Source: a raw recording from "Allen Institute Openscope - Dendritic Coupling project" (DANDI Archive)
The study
Two-photon calcium imaging at two depths of visual cortex in awake, head-fixed mice free to run on a wheel. Mice were habituated to Gabor sequences and natural movies, whose patterns were violated in later sessions. The collection was made to ask whether coupling between apical dendrites and cell bodies depends on how well visual input matches predictions.

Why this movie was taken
It is one excerpt of many recordings, not chosen for its content. Male mouse 644972 (Rbp4-Cre;Camk2a-tTA;Ai93, 160 days), anteromedial visual area; layer 5 pyramidal neurons express GCaMP6f (brighter when calcium rises with activity). Left: nominal depth 23 µm, aimed at apical dendrites. Right: 289 µm, aimed at cell bodies. Planes are simultaneous; a bright cell can ghost at the same spot in the other panel. Movies: 'worms' reversed then forward 0.8-9.8 s; 'flower' reversed 10.8-19.8 s; 'worms' forward then reversed 20.8-29.8 s; 'flower' reversed then forward 30.8-39.8 s; 'worms' reversed then forward 40.8-49.8 s; 1 s blanks between. Direction-switch times are not given. Mean running speed is 0 throughout. 160 frames over 50.12 s, about 0.31 s each, three raw frames averaged; motion-corrected and denoised by the authors; fixed contrast per panel, gamma 0.7. Scale not recorded; orientation may be rotated or mirrored.

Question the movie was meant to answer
Does activity in each plane change with the movies, their playback direction or the blanks, and how do the two planes relate in time?

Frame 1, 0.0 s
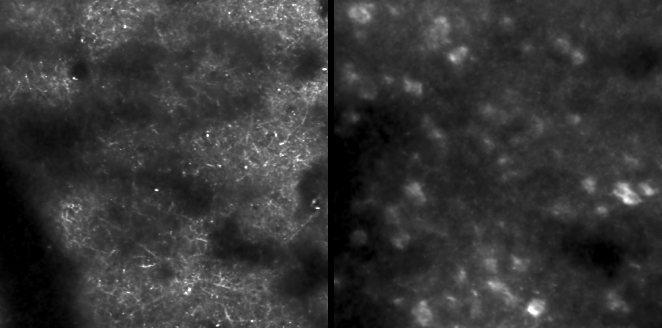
These are layer 5 pyramidal neurons of the anteromedial visual area, sampled at two levels. Their cell bodies, deep in cortex, drive the area's output. Each sends an apical dendrite toward the pia, where it branches into a tuft. From other work, tufts receive much long-range and feedback input, while basal and perisomatic dendrites receive more local and feedforward drive. Tuft calcium can come from local synaptic input, NMDA or calcium spikes, or back-propagating action potentials, whereas somatic GCaMP6f mainly reports spiking, smeared over hundreds of milliseconds. Reversing familiar movies should test whether violated predictions change either compartment or their coupling.

Now the mouse is still and the screen blank, 0.8 s before the first movie. The superficial plane is a dense mesh of thin processes and bright puncta, probably tuft branches and spines, or branches cut in cross-section, interrupted by dark bands that are probably surface vessels and their shadows. In the deep plane, scattered somata, some ring-like because the indicator is largely excluded from the nucleus, sit in dim neuropil. A few, including a clustered pair and one near the field's edge, are much brighter: they may be spiking spontaneously, or simply express more indicator. One frame cannot separate these, nor match any tuft to its soma.

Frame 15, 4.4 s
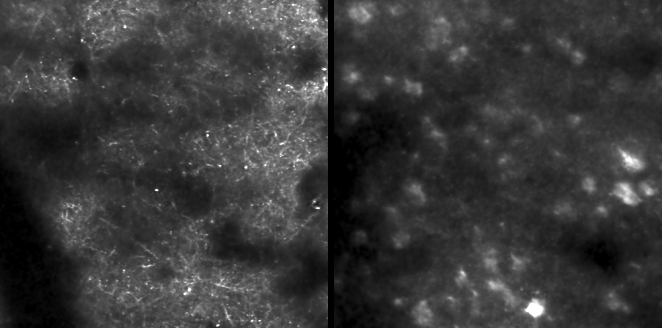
The layer 5 neurons fire in small, changing groups, with no common response to the reversed "worms" movie. One soma flares during the blank, before movie onset, and is back near baseline within about a second, so spontaneous spiking contributes. About 2.7 s into the movie, the bright cell near the field's edge and a smaller neighbour rise together. The bright cell stays high while the neighbour fades, probably because it fires a longer burst. A nearly invisible neuron beside the clustered pair then lights up at 4.4 s, its tapered end probably the base of a dendrite.

The clustered pair barely changes, so high indicator level or steady firing now explains it better than a transient; the edge cell is clearly active.

In the tuft plane, a straight process brightens at 2.2 s, dims, and brightens again at 3.5 s. That second time it is not alone: several well-separated branches light in the same sample as the edge cell, away from its matching position. A different set of branches lights at 4.4 s with the tapered neuron. Back-propagating spikes or shared drive could produce this joint timing, but two coincidences cannot assign branches to cells.

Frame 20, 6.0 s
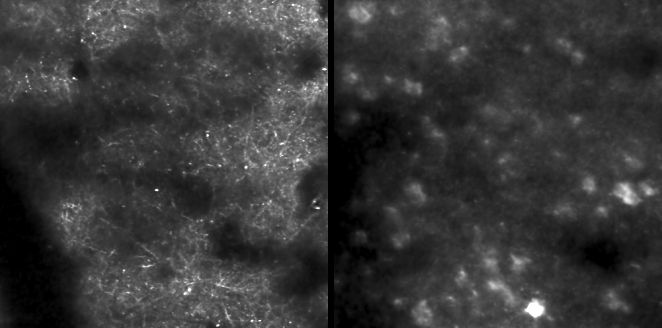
The tapered layer 5 neuron stops firing and clears its calcium. Its soma loses much of its brightness within about 0.3 s and is close to its faint resting level by 5.0 s, with little change after that. This fits a brief spike burst followed by pumping and buffering of calcium, as GCaMP6f decays over a few hundred milliseconds. The edge cell behaves differently: it dims steadily until 5.0 s, then brightens again by 5.7 s to about its earlier peak. A single burst would have kept fading, so it has probably fired a second burst. A small angular soma brightens modestly around 5.4 s and stays up, while the clustered pair stays steady, again favouring high indicator level or tonic activity.

In the tuft plane, the mesh keeps its pattern, with only slight changes in a few processes. Neither the tapered cell's decay nor the edge cell's second rise brings a broad dendritic event, unlike the edge cell's first rise at 3.5 s. The "worms" movie is still playing; without the switch time, none of these changes can be tied to playback direction.

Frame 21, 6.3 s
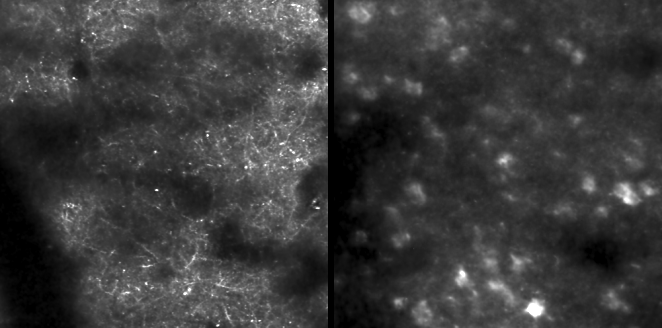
The layer 5 population begins a joint event: about ten deep profiles and more tuft sites than that raise their calcium within the same 0.3 s, the most nearly simultaneous activity so far. A soma in the middle of the deep plane and another nearer the edge cell brighten clearly. A smaller profile at the field's margin and a faint short process below the central soma, possibly a dendrite, rise too. The clustered pair changes only slightly and nothing dims, so this is new spiking in a subset of cells rather than tissue movement. The edge cell stays very bright.

In the tuft plane, a forked process brightens along its length over the same interval, and short branches and puncta in several distant parts of the mesh join it. The angular soma near the forked process's matching deep position was already bright and hardly changes, arguing against a ghost. Back-propagating spikes, dendritic events or shared input could each explain the joint rise, and 0.3 s sampling cannot say which compartment led. Shared visual drive during "worms" is possible, but so is spontaneous synchrony; one event cannot separate them.

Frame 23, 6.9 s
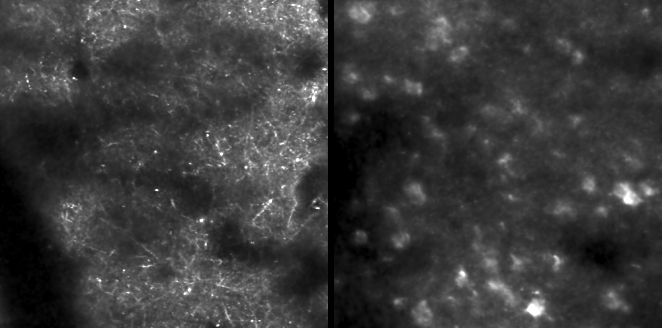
The layer 5 population is at the height of its joint event, with individual cells joining and leaving within it. At 6.6 s many deep profiles are active together; the central soma peaks there and loses most of its added signal by 6.9 s, as expected when a short burst ends and calcium is cleared. As it fades, a crescent-shaped profile beside the dark, probably vascular, gap rises to bright by 6.9 s; it is probably the cytoplasmic rim around a nucleus, or a neuron only partly in the plane. A diffuse soma at the far side brightens modestly. The clustered pair, steady until now, also brightens and peaks at 6.9 s, so its high baseline hides real activity. The edge cell remains very bright but is slowly declining.

In the tuft plane, the forked process dims while two long, thin branches light along their lengths and many short branches and puncta join, so the superficial plane peaks in the same 0.3-0.6 s as the somata. The long branches lie away from the crescent, although a faint curved profile at the crescent's matching position suggests a ghost there. So broad, simultaneous activity points to shared drive or to back-propagating spikes in many cells; it cannot assign any branch to a soma.

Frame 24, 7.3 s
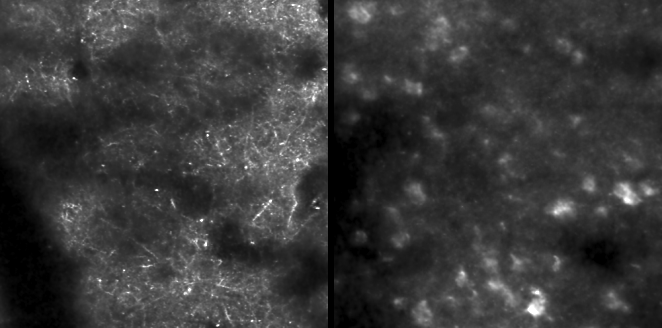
A layer 5 neuron between the clustered pair and the middle of the deep plane has probably just fired a burst as the joint event wanes. Its soma goes from barely above neuropil to one of the brighter cells within about 0.3 s, with a graded, irregular outline suggesting it lies partly out of focus. A small profile touching the edge cell also brightens, while the edge cell itself is still bright but fading. The crescent-shaped cell, the clustered pair and a middle soma dim, so the event ends cell by cell rather than all at once.

In the tuft plane, the two long branches brighten further and peak now, the one nearer the margin roughly doubling, while other branches fade. The newly active soma has no matching change at the corresponding superficial position, so ghosting does not explain it. The branches began to light one sample before this soma and reach their maximum in the same sample. That timing would suit a common cell or shared input, but without a traced connection it cannot show that dendritic input triggered the spikes.

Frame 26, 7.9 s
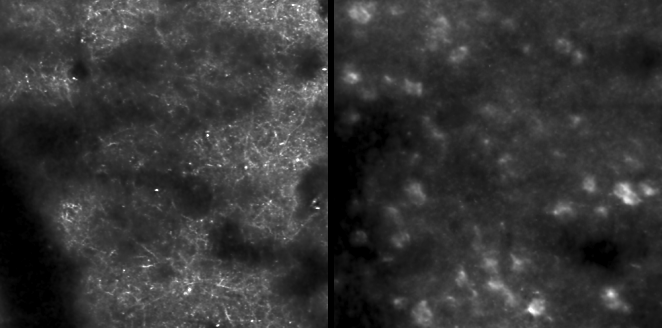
The layer 5 cells that fired in the joint event are clearing their calcium, and both planes fall quiet together. In the tuft plane, the two long branches lose most of their signal by 7.6 s and merge with the mesh by 7.9 s. The soma between the clustered pair and the middle holds most of its signal at 7.6 s, then drops, and is still above neuropil. Thin dendrites have more membrane per volume to pump calcium out, but the central soma emptied as fast a second earlier, so this soma's delay more probably means that it kept firing. The edge cell, bright for about four seconds, loses most of its added signal, so its long run of firing has ended.

The crescent nearly vanishes by 7.6 s, so a thin dendrite now seems at least as likely as the somatic rim I proposed. It rose and fell at nearly the same times as the branches, which makes shared drive or a common cell plausible, but unproven.

Activity moves on: one soma at the far margin brightens at 7.6 s, and another beyond the edge cell by 7.9 s, without an obvious tuft counterpart.

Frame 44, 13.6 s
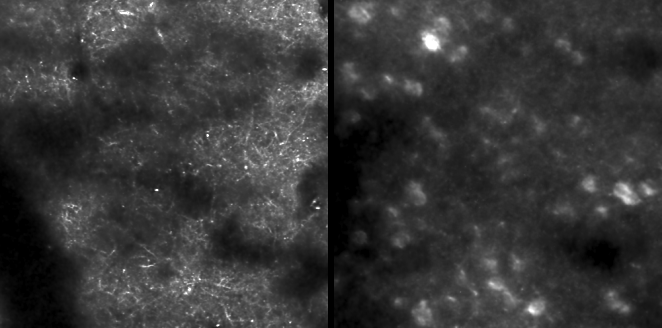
The layer 5 population quiets late in "worms" and through much of the blank, then fires stronger bursts after the reversed "flower" movie begins. The two cells last seen rising fall back by 8.8 s, and a small deep profile flares near the end of the blank. One soma is already bright at 11.3 s, about 0.5 s into "flower"; by 11.7 s it and a distant one are very bright. Both lose about two-thirds of their added signal by 12.6 s, as a cell near the far margin fires. By 13.6 s, an immediate neighbour of the brightest one is near saturation. Cells take turns even within a cluster, arguing against one sustained drive.

In the tuft plane, several short branches light at 11.7 s and fade by 12.6 s; a different group lights at 13.6 s. They do not match the active somata's positions, so ghosting is unlikely. Shared visual drive or back-propagating spikes could explain the joint timing. A few branches brighten before "flower", and one onset cannot separate movie content from chance or from playback direction.

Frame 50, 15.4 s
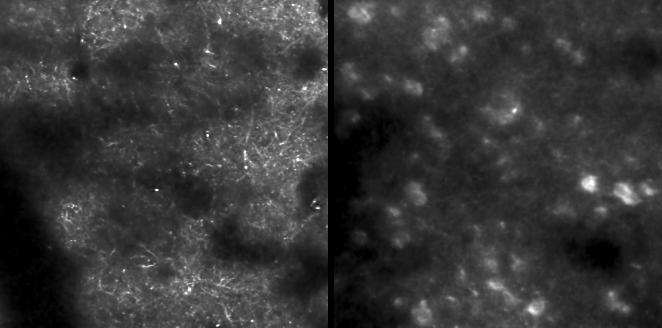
The layer 5 population alternates short, near-synchronous bursts with quiet gaps during reversed "flower". The near-saturated neuron from 13.6 s clears most of its calcium by 14.2 s, so its burst was probably brief. The tuft plane then acts almost alone: a long straight process and a short thick segment near it brighten at 14.2-14.5 s and fade by 14.8 s, while only one small deep profile flashes, at 14.5 s. Their parent somata may lie outside the imaged plane, or the events may be local to the dendrites.

After a lull, at 15.4 s the soma beside the clustered pair fires strongly, a mid-field cell lights as a crescent with a bright spot, probably its cytoplasmic rim and a dendrite base or crossing process, and another soma rises modestly. Several tuft branches and puncta brighten in the same frame. Their positions differ from the active somata, arguing against ghosting. Shared drive or back-propagating spikes would fit, but 0.3 s sampling cannot order the compartments, and the tuft-only event shows that visible activity in the two planes need not coincide.

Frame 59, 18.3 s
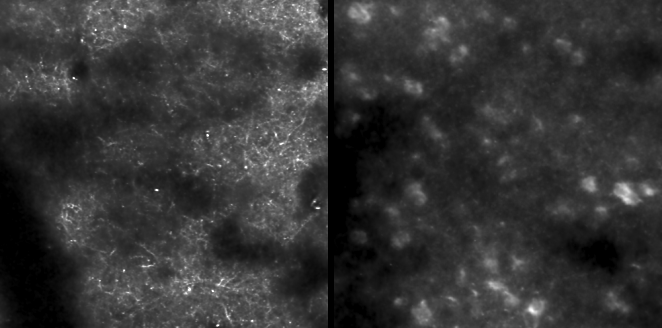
The layer 5 neurons finish the burst that began at 15.4 s, then a second, smaller event starts in the tuft plane and spreads over both planes. The soma beside the clustered pair saturates at 15.8 s as the mid-field crescent and its bright spot peak, and a thick tuft segment and several short branches intensify. By 16.4 s the crescent and branches have almost cleared, while the larger soma takes until about 17 s to approach its resting level. The crescent and spot rise and fall together, so they probably belong to one cell. The thick tuft segment lies near the saturated soma's matching position, but it is elongated and offset and loses most of its signal by 16.1 s while the soma stays bright, so it is not a simple ghost.

Two short branches light at 16.7 s and a forked tuft process flares at 17.0 s, persists at 17.3 s and largely fades by 17.7 s, while its matching deep position stays dim. One distant-pair cell rises modestly with it at 17.0 s and several other deep profiles at 17.3 s. Those somata could own the branches, or share input with them; a local dendritic event or an out-of-plane parent also remains possible. "Flower" plays in reverse throughout, so a direction switch cannot explain these bursts and lulls.

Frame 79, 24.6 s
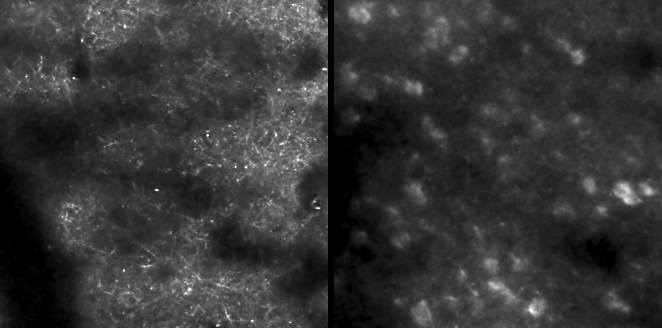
The layer 5 population idles through the end of "flower" and the blank, then fires a joint burst about a second into the forward "worms" movie. At 19.2 s, late in "flower", one soma in a group near the field's margin becomes very bright and is back near its resting level by 20.5 s; another cell fires briefly in the blank. At 21.4 s two somata begin to rise, and by 21.8 s five deep profiles are active. Most have cleared by 22.4 s, before another soma fires alone at 22.7-23.0 s. One member of a distant pair rises briefly at 24.3 s while its partner barely changes. The clustered pair stays bright and steady.

In the tuft plane, several branches begin to light at 21.4 s and about nine separate sites flare together at 21.8 s. The process closest to an active soma's matching position lights a sample before that soma, so it is not a ghost. Back-propagating spikes or shared input would fit.

This burst falls about as long after movie onset as the one at 11.7 s, so an onset response is possible. It involves mostly different somata, however, and the first "worms" onset had no comparable burst, so spontaneous synchrony remains as likely.

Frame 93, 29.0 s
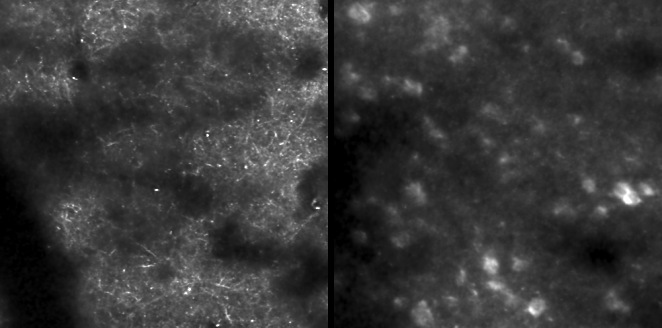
The layer 5 somata are nearly silent from about 25 to 26.2 s of "worms"; then one neuron fires repeatedly while the tuft plane becomes active almost alone. The distant-pair cell has cleared its calcium by 26.2 s. A soma on the far side of the dark, probably vascular, gap flares at 26.8 s, is near rest by 27.4 s and rises again, less strongly, at 29.0 s. This fits two brief bursts separated by a pause, with no matching change in its immediate neighbour. At 29.0 s the clustered pair also begins to brighten, adding activity to its high baseline, as at 6.9 s.

In the tuft plane, the long straight process that flared in the first "worms" movie lights along its length at 27.4 s and fades by 28.4 s. A ring-like soma near its upper end rises only faintly. At 28.1 s about fifteen scattered branches and puncta are bright while hardly any soma is. In V1 layer 5 neurons almost every tuft event also appears in the cell's own soma [PMC6974354], so parents outside this deep plane are the likelier source, though local dendritic events are possible. The direction switch could fall anywhere here, so no event can be called a violation response.

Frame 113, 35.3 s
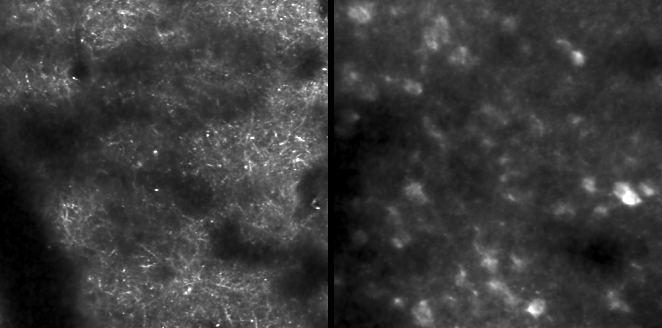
The layer 5 somata fire one of their stronger joint bursts just before "worms" ends, with little visible tuft activity. At 29.3 s a large diffuse soma goes from rest to near saturation while the clustered pair peaks and the soma across the gap, a distant-pair cell and others are also active; only two small tuft sites light. Low-rate back-propagating spikes that fade before the tuft could explain this, as could tufts outside this thin plane. By 29.9 s most of the calcium is cleared, only a compact spot on the large soma remaining.

Firing is weak through the blank and "flower" onset. At 31.5 s, 0.7 s after onset, one small soma, a distant-pair cell and a couple of tuft branches flash, far less than at the earlier "flower" onset, weakening the case for a reliable onset response.

The edge cell bursts at 33.4-33.7 s and then declines; several somata and tuft branches, including the long straight process, join it. At 35.3 s the clustered pair, a distant-pair cell and other profiles rise together with about twenty tuft sites. The sites that light here include a pair of distant puncta that also rose together at 6.3-6.9 s. Shared drive or back-propagating spikes are possible; the unknown switch time prevents linking any of this to reversal.

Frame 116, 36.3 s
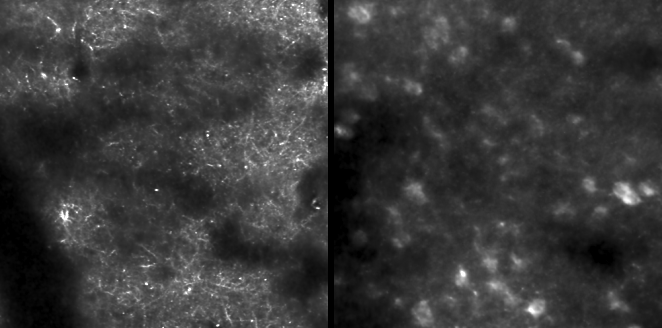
The layer 5 neurons keep handing activity from cell to cell during "flower". The clustered-pair member and distant-pair cell active at 35.3 s lose calcium over the next second. A soma at the field's far margin rises at 35.6 s, peaks at 35.9 s and has mostly cleared by 36.3 s, as a brief burst would. A compact spot in mid-field follows nearly the same course and is probably an apical dendrite crossing the plane, perhaps from a deeper parent cell. By 36.3 s, a small soma and another at the vascular gap light instead.

In the tuft plane, the puncta active at 35.3 s fade, while a straight process, two branches near it and a compact cluster of short branches brighten sharply at 35.9 s. The process and its two companions also flared together at 21.8 s, then with different somata, so they probably belong to one cell whose soma lies outside the plane, or to cells sharing input. They then dim, but the cluster stays bright as the marginal soma clears. Their matching deep positions stay dim, so ghosts are unlikely. The unknown switch time still prevents linking any change to reversal.

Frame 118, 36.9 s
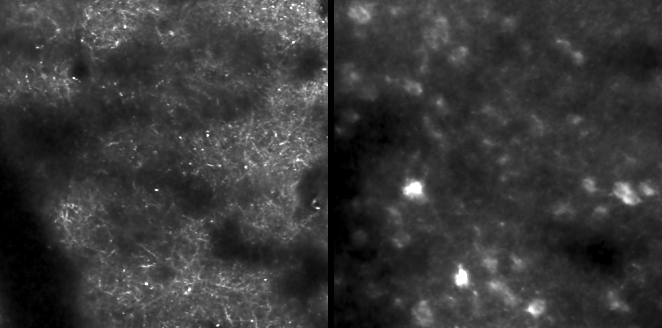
Two layer 5 neurons now fire strong bursts about 0.3 s apart, while the earlier tuft activity dies away. In the first cell, a compact spot on a dim soma was already bright at 36.3 s, and the whole cell body nears saturation at 36.6 s and stays there. The spot is probably its dendrite base, where a high surface-to-volume ratio lets calcium rise faster, though a crossing process is possible. The "small soma" in my last note was therefore probably only part of this cell. The second soma reaches about half its peak at 36.6 s and saturates by 36.9 s, suggesting added spikes, while the cell at the vascular gap fades.

In the tuft plane, the compact cluster and straight process lose most of their signal by 36.6 s, and only a few small branches and puncta newly brighten. The cluster lies off both somata's matching positions, so it is unlikely to be a ghost. It peaked before these bursts, but without traced connections that order cannot show tuft input drove them.

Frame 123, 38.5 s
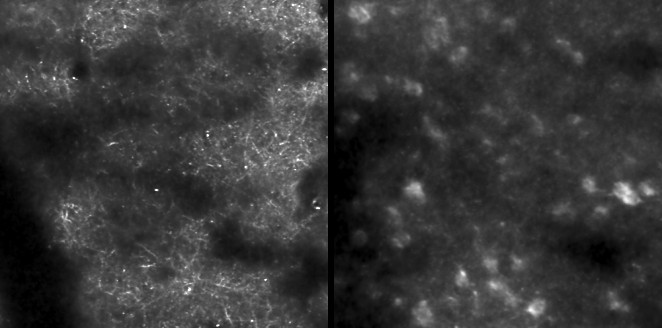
The two bursting layer 5 neurons clear calcium, and one then fires again. Both lose brightness by 37.2 s. The more dispersed soma dims further by 37.5 s, rebounds at 37.8 s and fades again by 38.5 s, which fits added spikes followed by clearance. The other soma mostly declines, pausing at 37.8 s, its compact spot outlasting the rest of the cell. Two small profiles elsewhere flash around 37.2 s and are probably dendrites or cells partly in the plane. The clustered pair holds its high baseline.

In the tuft plane, the compact cluster beside the vascular gap that flared at 35.9-36.3 s flares again at 37.5 s, stays bright at 37.8 s and has largely faded by 38.1 s. The forked process of the 6.3 s event joins only at 37.8 s. Both times the cluster lights one or two samples before the dispersed soma's burst, but it lies off that soma's matching position and may belong to another cell. Tuft input could have contributed, yet two repeats without a traced connection fit shared input or coincidence equally well, and the unknown switch time still precludes a reversal effect.

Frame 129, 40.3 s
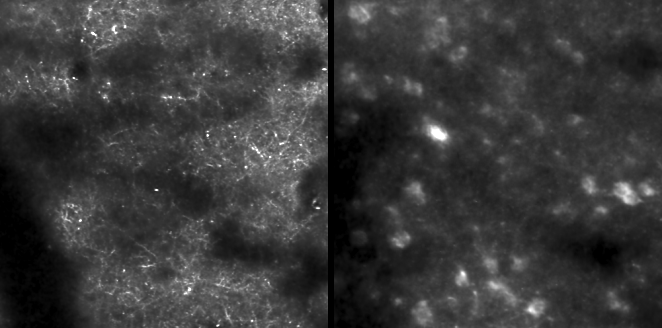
The layer 5 population stays quiet through the last second of "flower", then fires strongly just as the blank begins. One small soma beside the dark, probably vascular, region and a short tuft process rise only at 38.8 s, while a soma left bright by earlier firing slowly clears calcium. At 40.0 s a ring-like soma brightens around its dim nucleus, and an elongated soma rises modestly. By 40.3 s the ring-like cell is dimming but the elongated one is near saturation, suggesting added spikes.

In the tuft plane, one process lights at 40.0 s, then several separated groups of short branches and a long beaded process join at 40.3 s. The saturated soma leaves no comparable brightening at its matching position, so ghosting does not explain this tuft activity. Back-propagating spikes or shared input could. An offset response to "flower" ending at 39.8 s is possible, but earlier blanks showed no consistent one, so spontaneous activity fits as well.

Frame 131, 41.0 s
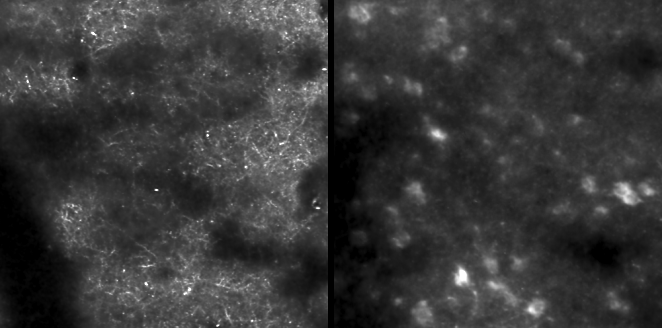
The layer 5 neurons that fired as the blank began are clearing calcium, while another bursts around "worms" onset. The elongated soma dims slightly by 40.7 s and clearly by 41.0 s, and the ring-like cell fades toward neuropil, so neither shows evidence of sustained firing. Between 40.7 and 41.0 s, the tapered soma with a compact bright spot nears saturation throughout its body, suggesting new spikes. Its spot was already bright, so it cannot show where this calcium rise began. The clustered pair holds its high baseline.

In the tuft plane, the beaded process largely fades by 40.7 s, while one group of short branches persists until then and fades by 41.0 s. Perhaps these belong to different cells or had different event durations. A few new puncta appear at 41.0 s, none directly over the bursting soma, so ghosting is unlikely.

"Worms" began only about 0.2 s earlier. A fast visual response is possible, but one cell's burst fits spontaneous firing equally well.

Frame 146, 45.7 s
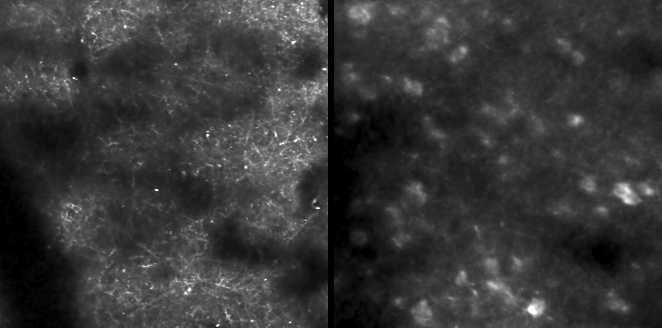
The layer 5 population falls nearly silent for several seconds of "worms", then a few cells resume firing. The elongated soma clears most of its calcium by 42.6 s. The tapered soma dims sharply by 41.6 s and more slowly afterwards, its compact spot still standing out from the rest of the cell. A thin dendrite base should clear quickly, so this persistence weakens my earlier reading of the spot; denser indicator-filled cytoplasm or an overlapping process fits at least as well.

From 43.5 to 44.8 s somata barely change, so this "worms" presentation evokes no sustained response here. The edge cell then rises at 45.1 s, peaks at 45.4 s and is already fading at 45.7 s, when a small mid-field soma brightens.

In the tuft plane, the long straight process that flared in both earlier "worms" movies lights again at 41.9 s, and a different straight process lights at 42.6-42.9 s and is gone by 43.5 s. Neither has a clear somatic counterpart, favouring an out-of-plane parent or a local event. The first process also flared during "flower" at 33.4 s, so it is not specific to "worms". Scattered puncta brighten at 45.7 s, away from the active somata's matching positions. The switch to forward playback could fall near the new firing, but its time is unknown.

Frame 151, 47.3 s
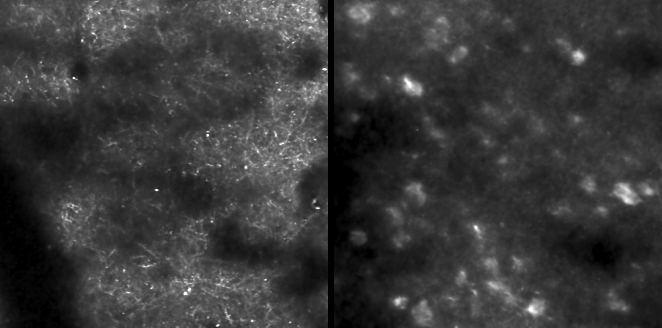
The layer 5 neurons move from one brief, scattered event to several cells firing almost together, this time with little visible tuft activity. An irregular mid-field profile flares at 46.0 s and is nearly gone by 46.3 s, perhaps a dendrite or a partly imaged cell. The small soma active at 45.7 s fades and the edge cell dims gradually, as expected when firing slows and calcium is cleared. A small soma near the margin fires at 47.0 s. By 47.3 s an elongated soma and one member of the distant pair brighten sharply, along with a thin process, probably a dendrite; the pair's other member changes little.

In the tuft plane, the scattered puncta mostly fade by 46.3 s, and no branch group clearly joins the later somatic burst. Back-propagating spikes may weaken before reaching the tuft, or these cells' tufts may lie outside this thin plane. So visible dissociation runs both ways, and shared visual drive during "worms" remains unproven.

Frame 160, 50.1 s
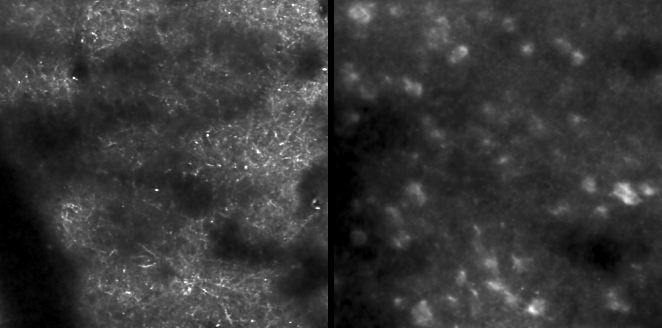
The layer 5 neurons end their burst and fall quiet for most of the remaining "worms" movie. By 47.9 s the elongated soma, the distant-pair member and the thin process have lost most of their added signal, so firing was probably brief. One soma beside the dark vascular region rises modestly at 47.9 s and fades. A compact mid-field profile brightens at 49.2 s and is fainter at 50.1 s. The edge cell declines slowly, while the clustered pair keeps its high baseline.

In the tuft plane, the long straight process and a few other sites flare at 47.6 s, one sample after the somata peaked, so the burst may not have been confined to cell bodies. Aligned segments of another process flare at 49.2 s and are gone by 49.8 s. The deep plane shows no matching change at their position, so this is not a ghost. It is probably a dendritic event, local or from an out-of-plane parent.

At 50.1 s, 0.3 s into the blank, the small soma that flashed at 1.3 s, two others and a few tuft puncta brighten modestly, too little to establish an offset response. Overall, activity in the two planes rises and falls together at this sampling rate, with some one-sided events and no consistent locking to movies or blanks; playback direction remains untested.

